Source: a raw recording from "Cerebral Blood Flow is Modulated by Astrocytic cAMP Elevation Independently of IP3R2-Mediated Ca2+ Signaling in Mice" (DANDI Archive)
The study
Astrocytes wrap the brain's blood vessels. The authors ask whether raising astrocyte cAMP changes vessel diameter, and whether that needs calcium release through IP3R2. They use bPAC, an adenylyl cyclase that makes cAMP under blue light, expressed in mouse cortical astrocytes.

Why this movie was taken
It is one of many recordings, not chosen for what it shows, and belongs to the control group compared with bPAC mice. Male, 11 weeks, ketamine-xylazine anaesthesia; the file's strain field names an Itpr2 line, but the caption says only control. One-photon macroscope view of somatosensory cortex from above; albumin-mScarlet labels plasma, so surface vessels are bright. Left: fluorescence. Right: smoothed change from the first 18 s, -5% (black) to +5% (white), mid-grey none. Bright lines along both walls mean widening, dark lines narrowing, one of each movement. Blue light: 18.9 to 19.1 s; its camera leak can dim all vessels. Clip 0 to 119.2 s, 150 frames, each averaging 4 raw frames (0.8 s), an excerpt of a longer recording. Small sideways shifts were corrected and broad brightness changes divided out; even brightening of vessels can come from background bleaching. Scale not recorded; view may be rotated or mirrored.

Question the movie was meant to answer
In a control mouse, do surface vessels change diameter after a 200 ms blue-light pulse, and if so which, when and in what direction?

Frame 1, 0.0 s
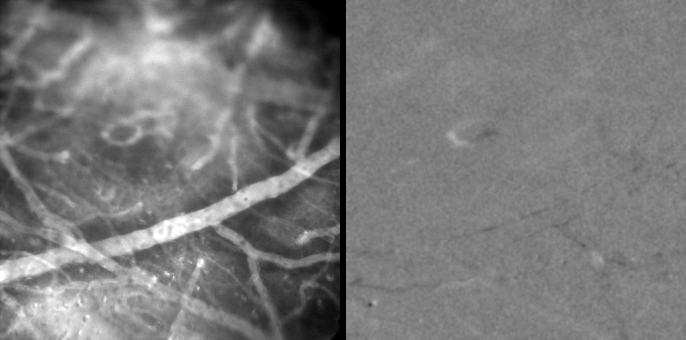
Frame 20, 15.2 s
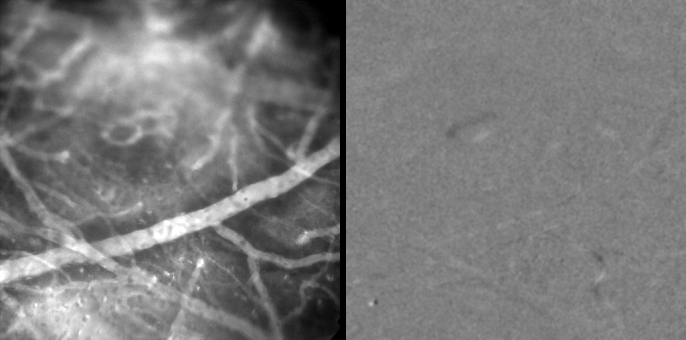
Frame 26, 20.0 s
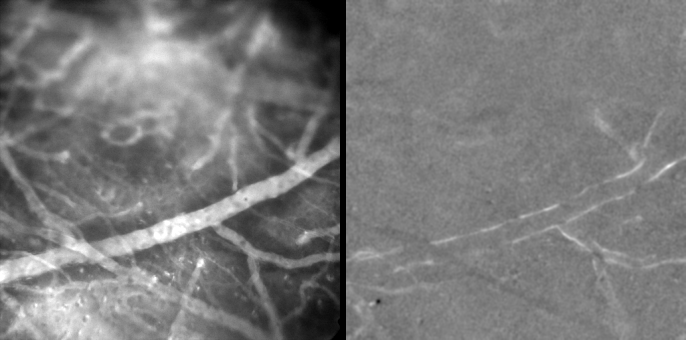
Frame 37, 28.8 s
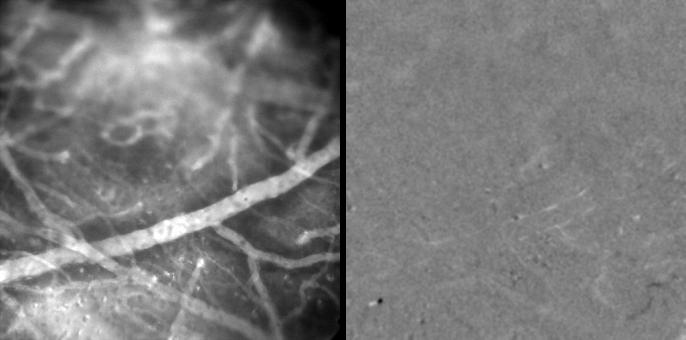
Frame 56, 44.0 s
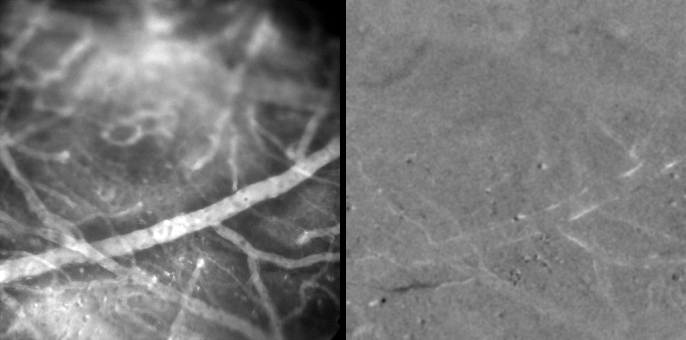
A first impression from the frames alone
Largest shared widening of the clip coincides with the blue pulse in a control mouse. At 20.0 s both trunk walls and both edges of the branches are bright. Most of this is gone by 23.2 s, and a weak tail remains at 27.2 s. My earlier notes put the peak at 20.8 s, at about 1.7% in the trunk and more in the branches. Vessels of different orientation widen together, so tissue shift cannot explain it. Blue light alone is known to widen arterioles in unmodified mice under this anaesthesia (PMC5290324). A faint rise at 17.6-18.4 s precedes the light, so a coincident spontaneous swing is equally possible. It matters because a control that responds to light would shift the baseline for bPAC mice.

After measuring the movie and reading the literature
Control-mouse vessels widened around one blue flash
In one recording of a mouse listed as a control, a broad brain-surface vessel and several of its branches widened by about 2 to 4% for roughly 4 seconds around a brief blue flash; the rise may have begun just before the flash and did not recur in another recording of the same animal, so the flash is not shown to be the cause.

No test here can show that the light caused the widening: there is one pulse per recording, no sham pulse and no physiology. The closest available test, the same pulse in another recording of the same animal, was negative (183, z -0.7). A 3 s pulse in that animal also showed none, although leak weakens that test.

What is seen is firm. Around the flash the trunk widened 1.6-2.4%, its side branch 4.3%, the lower arm 2.7% and one tributary 3.3%, peaking at 20.8 s. In 6 of 13 traced segments, three of them on the one trunk, no other time in the clip had as large a step. Both walls moved outwards with a stable lumen, so it is neither shift nor focus change. After detrending it is about twice any other shared excursion.

Processing is unlikely to have made it. Camera leak is confined to frame 25, widening lasts to about frame 29, and noise in successive frames is uncorrelated. Averaging four raw frames does limit onset timing to 0.8 s, and the excerpt gives only about two minutes of comparison; rarer spontaneous swings of this size in the full recording cannot be excluded.

Did it begin before the light? Probably, but not securely. Frame 24 contains no detectable leak and already shows faint bright walls. The right trunk segment rose 1.07%, unmatched elsewhere, but the six-vessel rise is matched at 3 of 129 other times, 8 of 129 without that segment, and the level reached is not unusual. The same vessels also widen together spontaneously near 12, 43, 71, 80 and 103 s.

Two other animals show small wall steps: 177 (z 2.4, single vessels rising beforehand and going higher later) and 147 (z 4.0, but 0 of 3 traced vessels widened). I put about even odds on some light contribution and 40% on a wholly spontaneous swing (inference).

The idea is known. Blue light alone dilates arterioles under ketamine-xylazine, sparing veins (PMC5290324). In the same kind of thinned-skull albumin-mScarlet preparation, awake control mice widened after LED light (PMC10487464). The source paper was not found. What remains is a caution about single control trials. Vessel type, light power and scale are not established.

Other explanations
1. Wholly spontaneous swing, about 40%. For: likely rise before light; the same vessels co-vary at other times (r 0.37-0.78) with smaller joint widenings near 12, 43, 71, 80, 103 s; negative repeat in 183. Against: about twice any other detrended excursion, and no other step as large.
2. Light alone on a resting vessel (included in the 50% for light, about 15%). Possible because the pre-light rise is not decisive (8/129 without one segment). Against: 183 negative. Light power is not recorded; if it matched the sibling paper (about 3 mW over 2x2 mm, an assumption) the energy would be about 0.6 mJ, near the published 0.4-0.8 mJ threshold but spread over a larger area.
3. Systemic event such as a breath or pressure change, or unrecorded cue, about 7%. For: fast, shared, and the lower-right crossing vessel also widened 1.0%. Against: upper-left crossing and deep vessels did not. No physiology available.
4. Leak or processing artefact, about 2%. Leak is only in frame 25; widening lasts to frame 29.
5. Shift or focus change, about 1%. Both walls brighten, lumen stable.

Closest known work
PMC10487464 (passages opened), nearest preparation: albumin-mScarlet, thinned skull, blue LED. Control mice widened by 17.9 +/- 1.2% (maximum, 14 arterioles, 5 mice); authors suggest visual sensing and startle and say a direct light effect cannot be excluded. Differs: awake, 3 s pulse, larger response.
PMC5290324 (passages opened), nearest mechanism: blue light dilates arterioles in unmodified mice under ketamine-xylazine, also with one 100 ms 5 mW pulse (14 +/- 9%); veins unaffected. Differs: focused fibre, mainly olfactory bulb, larger effect.
PMC11023696 (abstract only): vessel oscillations entrained by visual stimuli in awake mice.
Left as new: nothing established; only a small, single, unreplicated instance under anaesthesia with a wide-field 200 ms flash.

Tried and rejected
My first draft said the widening began before the flash and that this rise was unmatched. Per-vessel testing narrowed it: unmatched in 1 of 13 segments, composite 3/129. My statement that crossing vessels barely changed was also corrected: the lower-right one widened 1.0% (0/123).
Wall index with the first 22 frames as reference mixed drift with signal; repeated with a whole-clip reference and detrending. Maximum at the pulse in 184: not above other times (z 0.3) and leak-affected. Regular rhythm: no strong period. Artery or vein from wall texture: undecidable. Movie 134 (calcium) not opened.

